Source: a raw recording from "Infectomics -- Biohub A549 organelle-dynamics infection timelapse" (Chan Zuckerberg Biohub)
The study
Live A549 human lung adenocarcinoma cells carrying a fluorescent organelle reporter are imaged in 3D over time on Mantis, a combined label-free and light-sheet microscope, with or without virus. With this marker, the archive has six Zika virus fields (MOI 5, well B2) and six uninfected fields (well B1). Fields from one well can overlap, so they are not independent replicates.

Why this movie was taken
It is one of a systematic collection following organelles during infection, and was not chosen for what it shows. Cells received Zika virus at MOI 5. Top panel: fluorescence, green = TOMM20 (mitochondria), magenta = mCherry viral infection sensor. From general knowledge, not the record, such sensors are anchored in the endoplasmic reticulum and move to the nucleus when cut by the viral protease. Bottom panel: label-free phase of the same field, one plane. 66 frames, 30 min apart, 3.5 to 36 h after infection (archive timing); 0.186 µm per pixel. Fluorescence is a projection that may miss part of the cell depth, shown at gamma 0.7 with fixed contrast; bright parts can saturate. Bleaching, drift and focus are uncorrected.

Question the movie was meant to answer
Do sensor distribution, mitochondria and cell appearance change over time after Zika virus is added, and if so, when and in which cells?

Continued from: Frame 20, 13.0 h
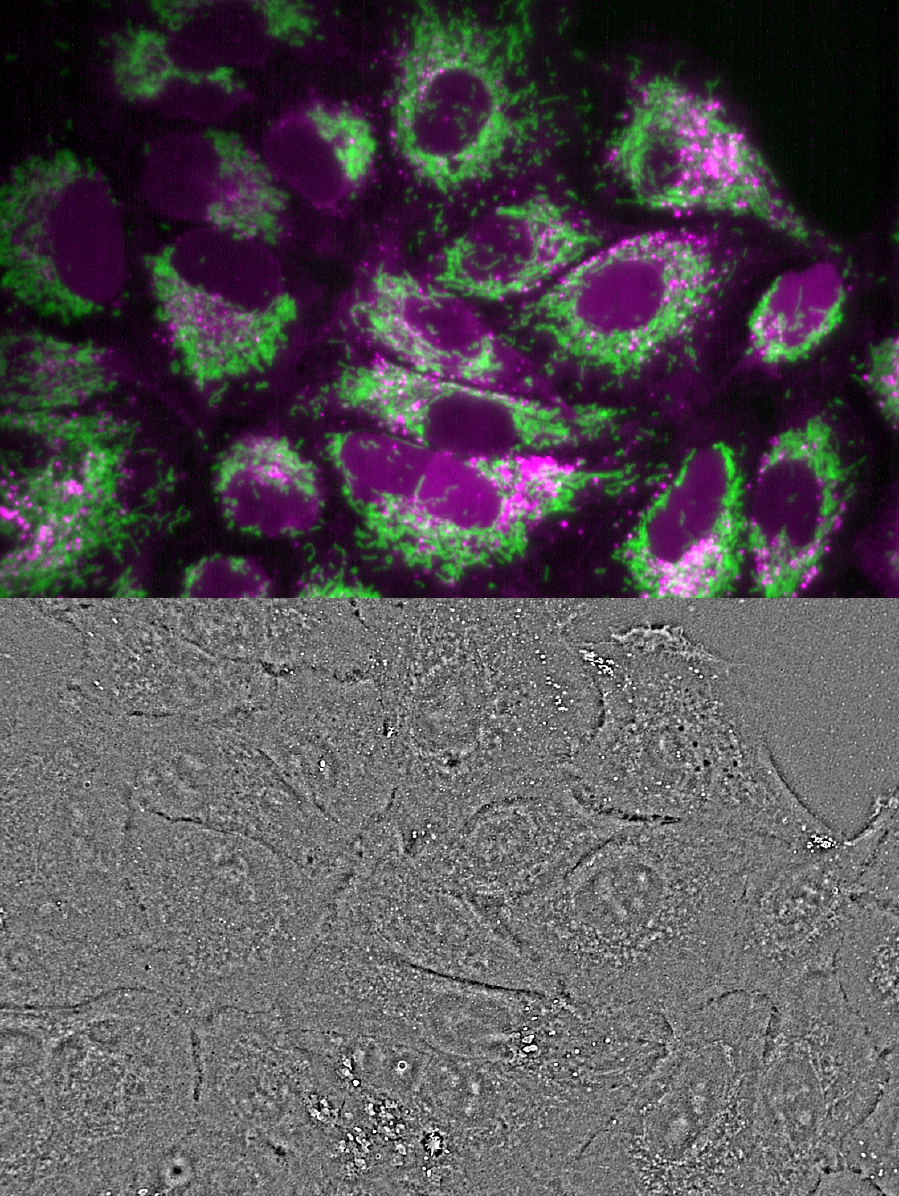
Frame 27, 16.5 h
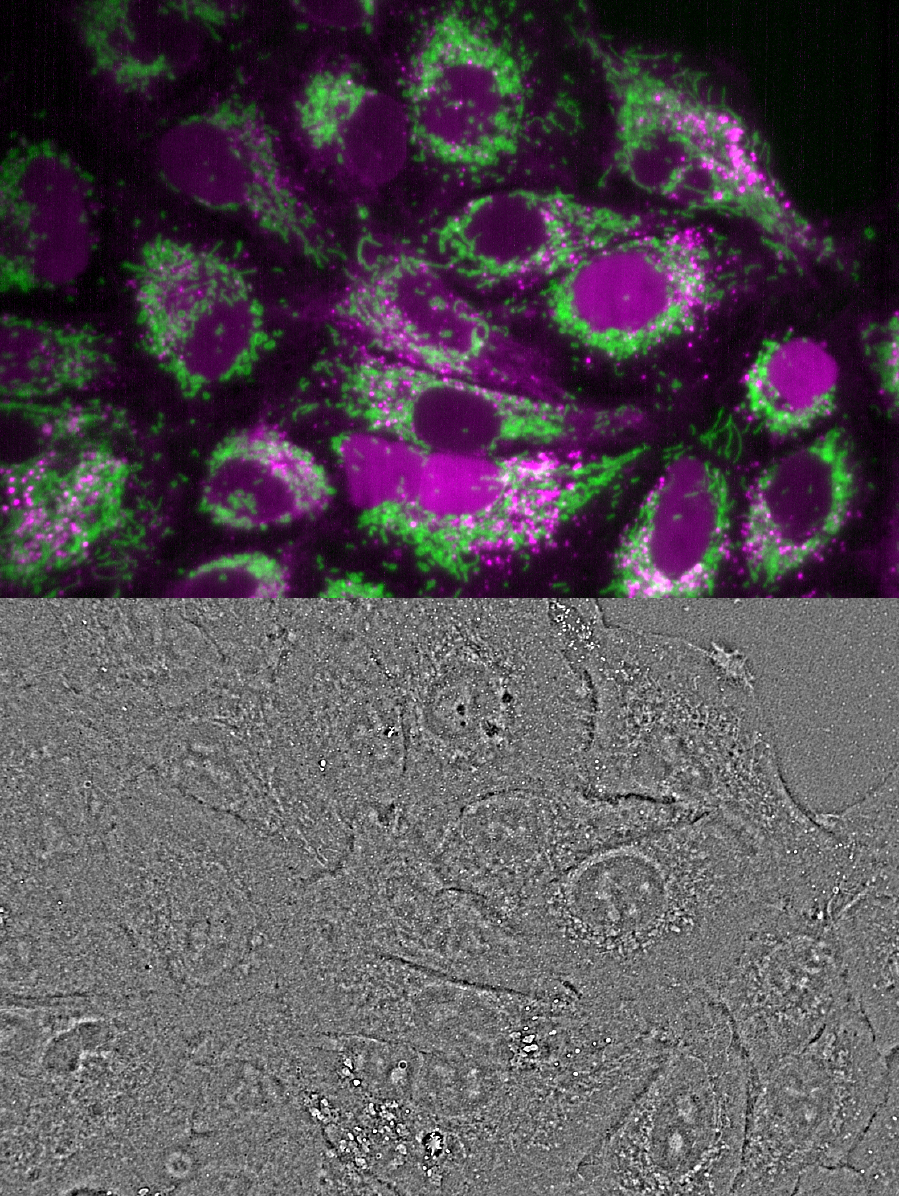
The sensor now gives its first convincing selective response. The candidate oval nucleus brightens steadily from 13.0 to 16.5 h without shrinking, while the nuclei above and below it stay dim. Cell thickening, raised earlier, is therefore a weaker explanation, and viral protease releasing mCherry into the nucleus is now the likelier one. The paired nuclei brighten too, including the part of the left nucleus outside the overlap, so overlap alone no longer explains that rise. The compact cell by the gap also brightens, but its nucleus rounds up, so thickening could contribute. Infection seems to advance at different rates in different cells, perhaps because they received or began translating viral RNA unequally.

The oval cell gathers its mitochondria into a denser ring, with granules around its nucleus clearer in phase. The paired-nuclei cell instead sends long tubules into a tapering process from 15.5 h, so protease activity, if present, has not brought general mitochondrial fragmentation.

Another cell, at the upper border, is rounded at 14.5 h, probably in mitosis.

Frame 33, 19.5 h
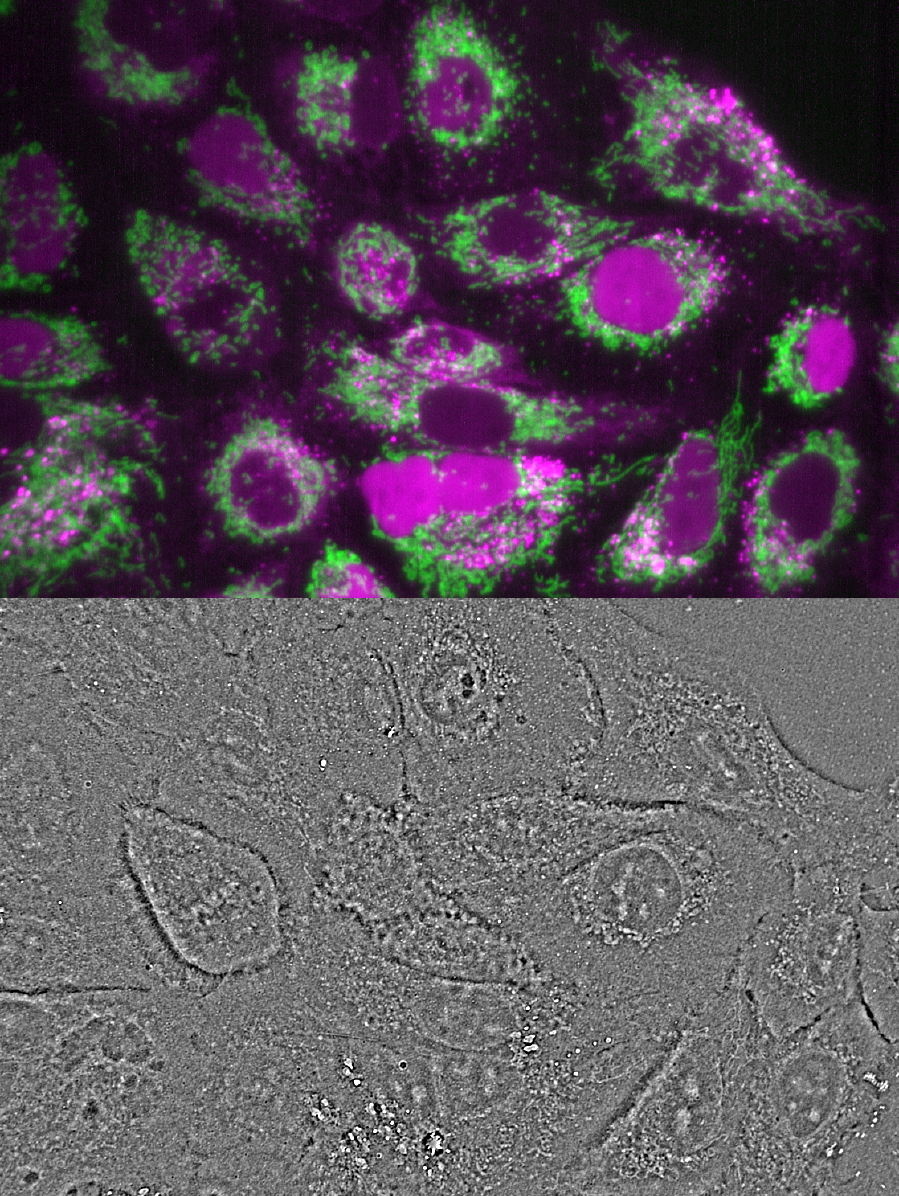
The sensor response strengthens in the same cells and appears in others, while cells without it keep cycling. mCherry rises by about a third more in the oval nucleus, yet the nuclei above and below it stay dim, which supports continued protease cleavage rather than a field-wide change. The paired nuclei also brighten. The compact cell's nucleus stays bright while lengthening from round to oval, so rounding alone no longer accounts for its signal. A slower responder joins near the top of the sheet: its nucleus, bordered by refractile granules in phase, is now nearly three times as bright as at 11 h. Beside the paired-nuclei cell, a nucleus only partly in view is bright too.

Around the oval nucleus, mitochondria keep their dense ring without clear fragmentation. The paired-nuclei cell largely withdraws its tapering process, and puncta crowd beside one nucleus by 19.5 h, perhaps lysosomes concentrated as the cell compacts.

A dim-nucleus cell between them and the left side of the sheet contracts by 18.5 h, becomes two small cells by 19.0 h, and begins respreading by 19.5 h. At 19.5 h its neighbour gains a sharp refractile border fringed by fibres as its nuclear outline fades, probably entering mitosis. Neither cell shows a sensor response, though early infection cannot be excluded.

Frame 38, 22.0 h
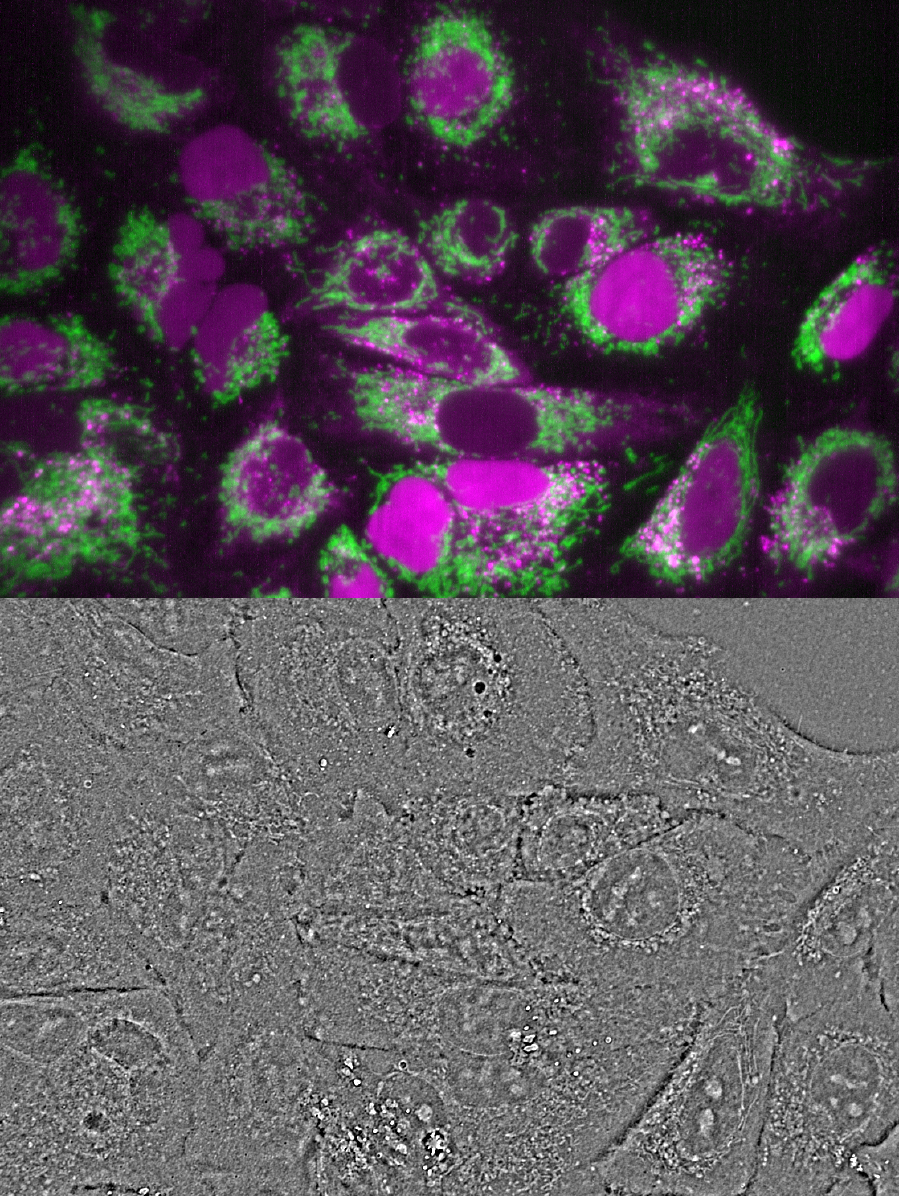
Two more cells complete division while the sensor response persists in others. The cell thought to be entering mitosis at 19.5 h pinches into two by 20.0 h and re-spreads by 21.0 h. One daughter rebuilds a nucleus with several lobes, perhaps from lagging chromosomes, though normal reassembly could still smooth it. The dim-nucleus cell above the oval nucleus rounds by 20.5 h, splits by 21.0 h and re-forms two dim nuclei by 22.0 h. Each pair partitions its mitochondria, which spread out again as the daughters flatten.

The paired nuclei now slide apart, and each remains bright alone, so overlap cannot explain their signal. A thin mitochondrial line between them leaves two cells or one binucleate cell possible. The compact cell elongates while its nucleus stays bright, further weakening thickening as an explanation. The oval nucleus rises only a little more and is not yet at the display's limit, so its response is slowing. The responder near the top keeps gaining, by about 40% since 19.5 h.

In the upper left of the sheet, another nucleus brightens modestly as it becomes rounder, a possible new responder. No responding cell shows clear mitochondrial collapse.

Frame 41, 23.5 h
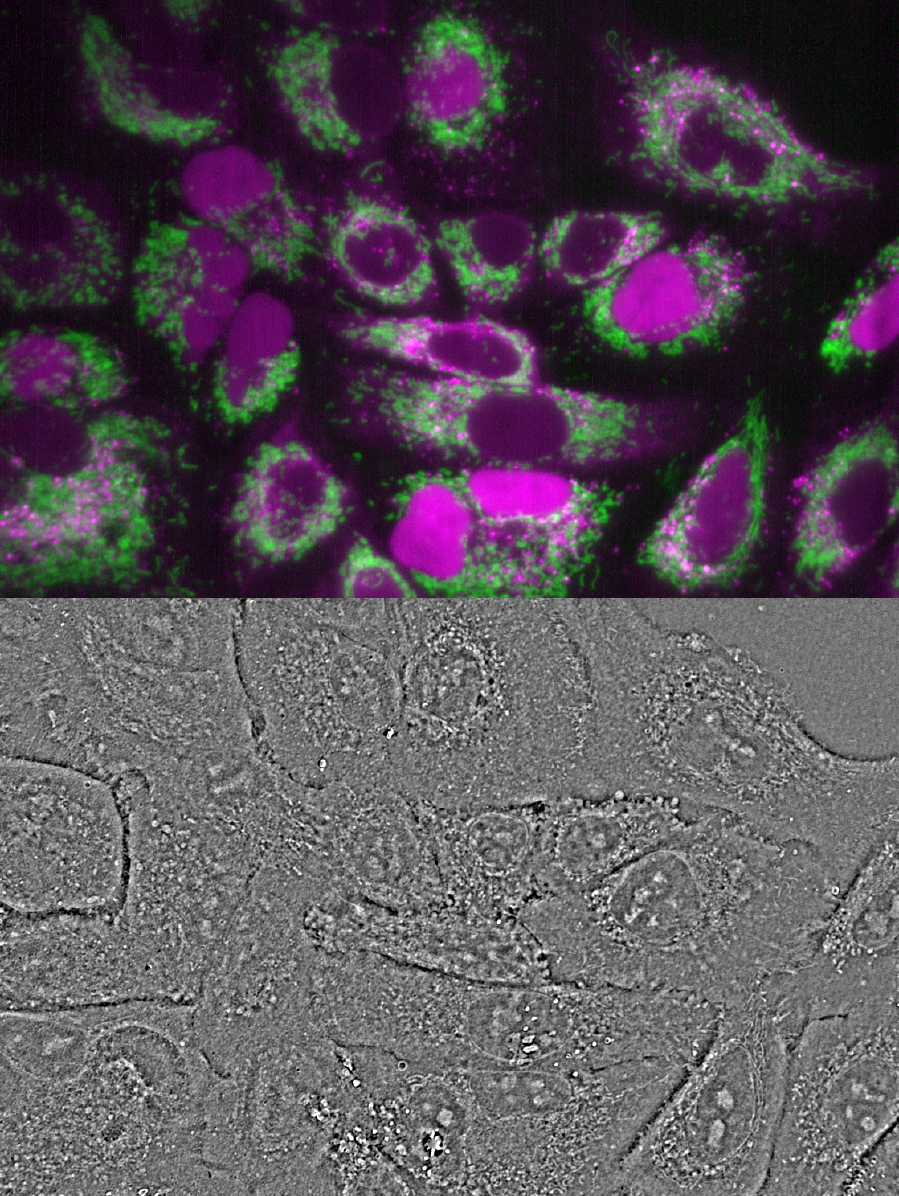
The sensor split persists while the sheet keeps cycling. The paired nuclei hold steady and the oval nucleus dips slightly, all below the display's limit, and dim nuclei beside them stay dim, so the strongest responses have levelled off without spreading to neighbours. The slower responder near the top still gains. The possible new responder in the upper left hardly brightens, so its infection remains uncertain. In the bright cells, mitochondria remain clustered around the nuclei or spread through the cytoplasm, without clear collapse.

At the far left, a flat cell gains a sharp refractile border between 23.0 and 23.5 h. Its mitochondria become sparse in the projection, and its nucleus loses its outline and its mCherry contrast, probably because the cell is entering mitosis and the nuclear envelope is opening. The several-lobed daughter nucleus keeps deep lobes more than two hours after it re-formed, which favours a lasting defect from a faulty division over ordinary reassembly. The dim-nucleus daughters above the oval cell keep re-spreading.

The narrow cell between them and the large dim-nucleus cell compacts, with mCherry massing beside its nucleus. The nucleus itself stays dim, so crowding of ER or lysosomes explains this better than cleavage.

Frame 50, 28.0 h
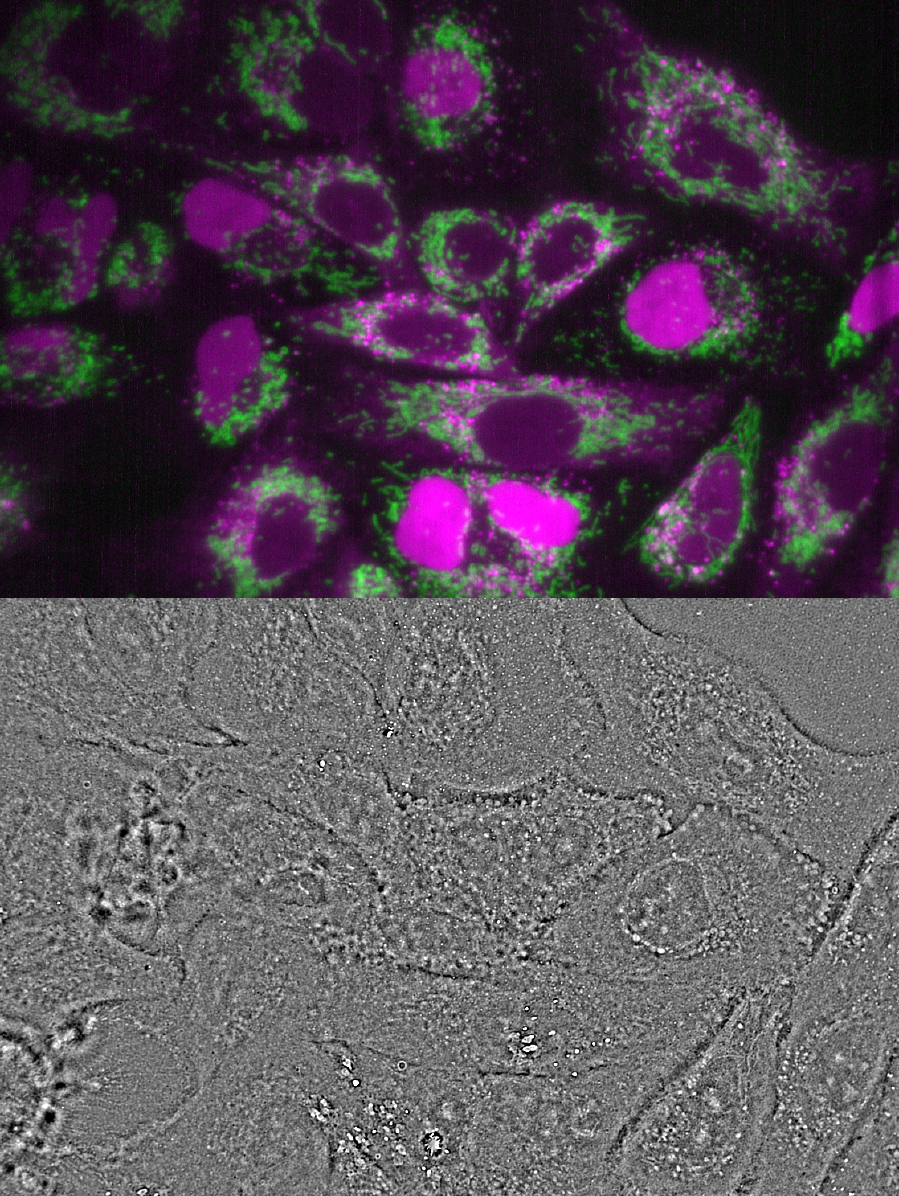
Two cells with moderate or dim nuclear mCherry collapse on the left of the sheet, while the strong sensor responders persist. The cell with the lobed nucleus draws in behind a scalloped refractile border by 25.0 h, yet keeps that nucleus, still lobed, through 27.5 h, which argues against mitosis. By 28.0 h it is a small blebbing body with compacted mitochondria and no distinct nucleus, probably dying by apoptosis; its faulty division may have contributed. Its sister survives with a moderately bright nucleus. The large neighbour below shows rounded bodies at 25.0 to 25.5 h, then retracts between 27.5 and 28.0 h, leaving thin fibres and a bubbling margin. Death is likely, although mitotic rounding remains possible.

The far-left cell completes its mitosis. It is fully rounded at 24.0 h, and by 24.5 h two daughters lie there with a new border between them. The one in fuller view has a nucleus bent around its clustered mitochondria by 25.0 h.

The oval nucleus and the responder near the top stay bright, and the paired nuclei reach the display's limit by 28.0 h. Between the paired nuclei a rounded zone poor in mitochondria has opened. Around the oval nucleus, the mitochondrial ring becomes thinner and more one-sided, without clear collapse. Sensor response therefore does not predict which cells fail first here.

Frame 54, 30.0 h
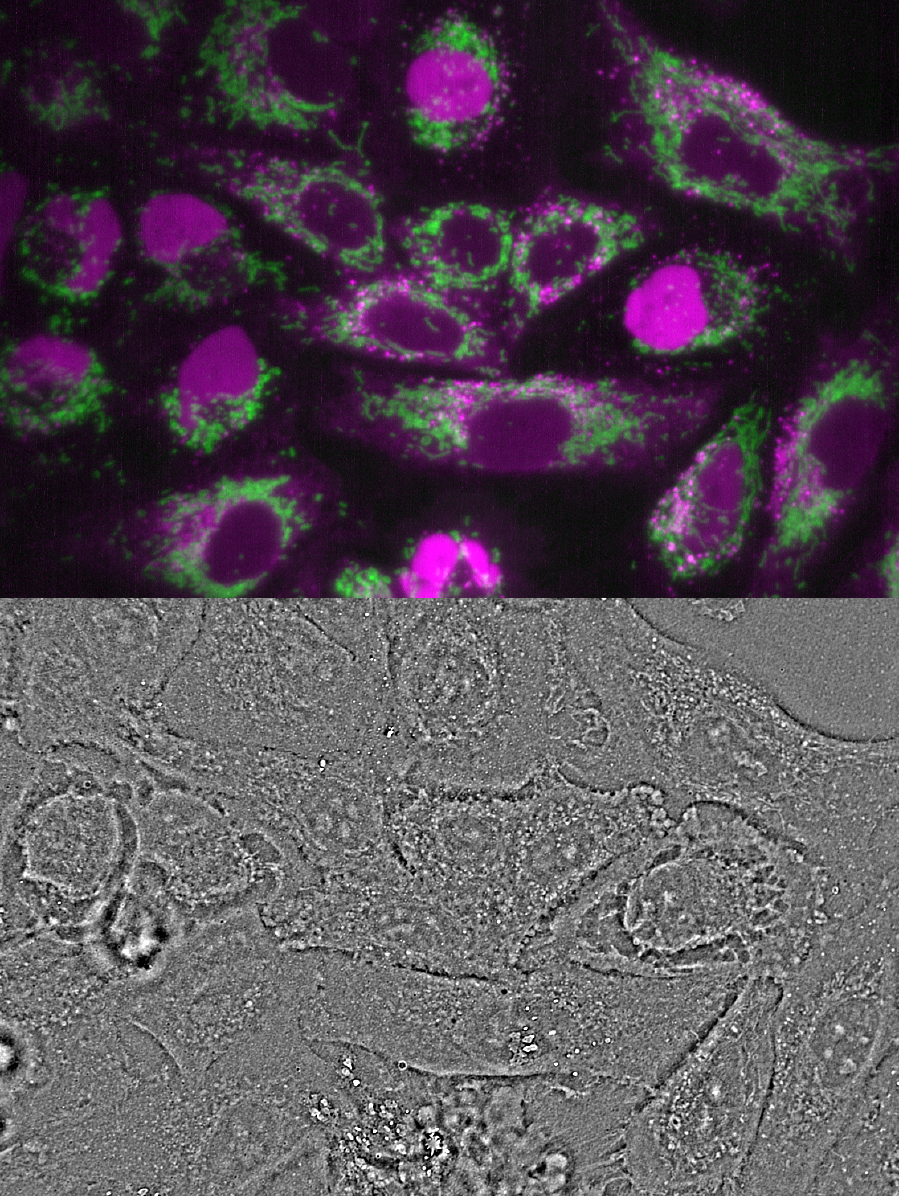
The strongest sensor responder dies abruptly. Both paired nuclei stay large, with mitochondria around them, through 29.5 h; by 30.0 h they are small, bright and pressed together, most of the surrounding TOMM20 signal has drawn in or gone, and phase shows a bubbling, blebbing mass. Apoptosis is likely, with caspase-driven actomyosin contraction, though another lytic route remains possible. Their joint collapse favours one binucleate cell. mCherry was high for hours beforehand, so infection may have caused the death, but the earlier deaths of moderate or dim cells show that it is not the only path.

The oval-nucleus cell is contracting too: from 29.0 h a scalloped refractile border closes around its nucleus, which stays intact. The compact responder has left the field. Several moderately bright nuclei on the left sit off-centre beside their mitochondria, including the sister of the dead lobed cell and a daughter of the division at 24.5 h, so newborn cells can become responders. One adjoins a rounded, mitochondria-poor zone, perhaps a viral replication region. Two cells there also gain thick borders.

The large neighbour becomes a shrinking, blebbing body, supporting death over mitosis. Dim-nucleus cells keep tubular mitochondria, and one in the upper left rounds up at 29.5 h and is flat again by 30.0 h, probably dividing.

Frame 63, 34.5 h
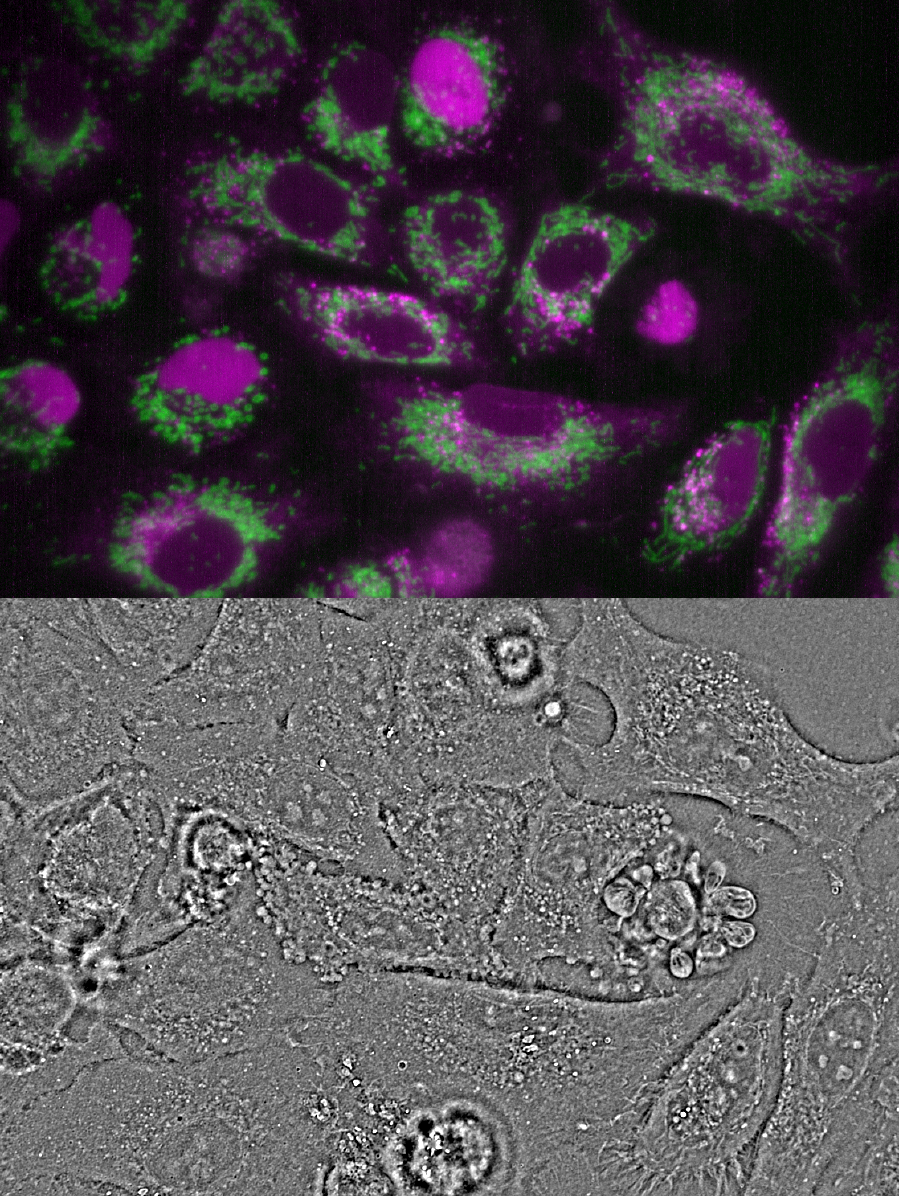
Cells with a sensor response now die one after another, while cells with dim nuclei keep tubular mitochondria and even divide. The paired-nuclei cell breaks into bright mCherry bodies by 30.5 h, favouring apoptosis. By 31.5 h diffuse mCherry fills its spiky remnant, and by 32.0 h only a round body without clear TOMM20 remains, probably after membranes failed (secondary necrosis). On the left, the responder beside the mitochondria-poor zone shrinks and blebs by 33.5 h, then dims. The oval-nucleus cell keeps its large nucleus through 34.0 h, but by 34.5 h it is condensed, ringed by large blebs and without TOMM20. Its contraction thus preceded collapse by about five hours.

Infection probably contributes, but timing varies: another strongly bright cell survives near the top of the sheet. Right beside it, a dim-nucleus cell rounds up at 32.0 h, and two small cells with their own mitochondria lie there by 32.5 h. One surviving left responder has mitochondria broken into short dots and small rings around its nucleus, suggesting fragmentation and perhaps swelling.

The large dim-nucleus cell shifts its mitochondria toward the space left by the paired-nuclei cell and its nucleus away, probably repolarising as it spreads there.

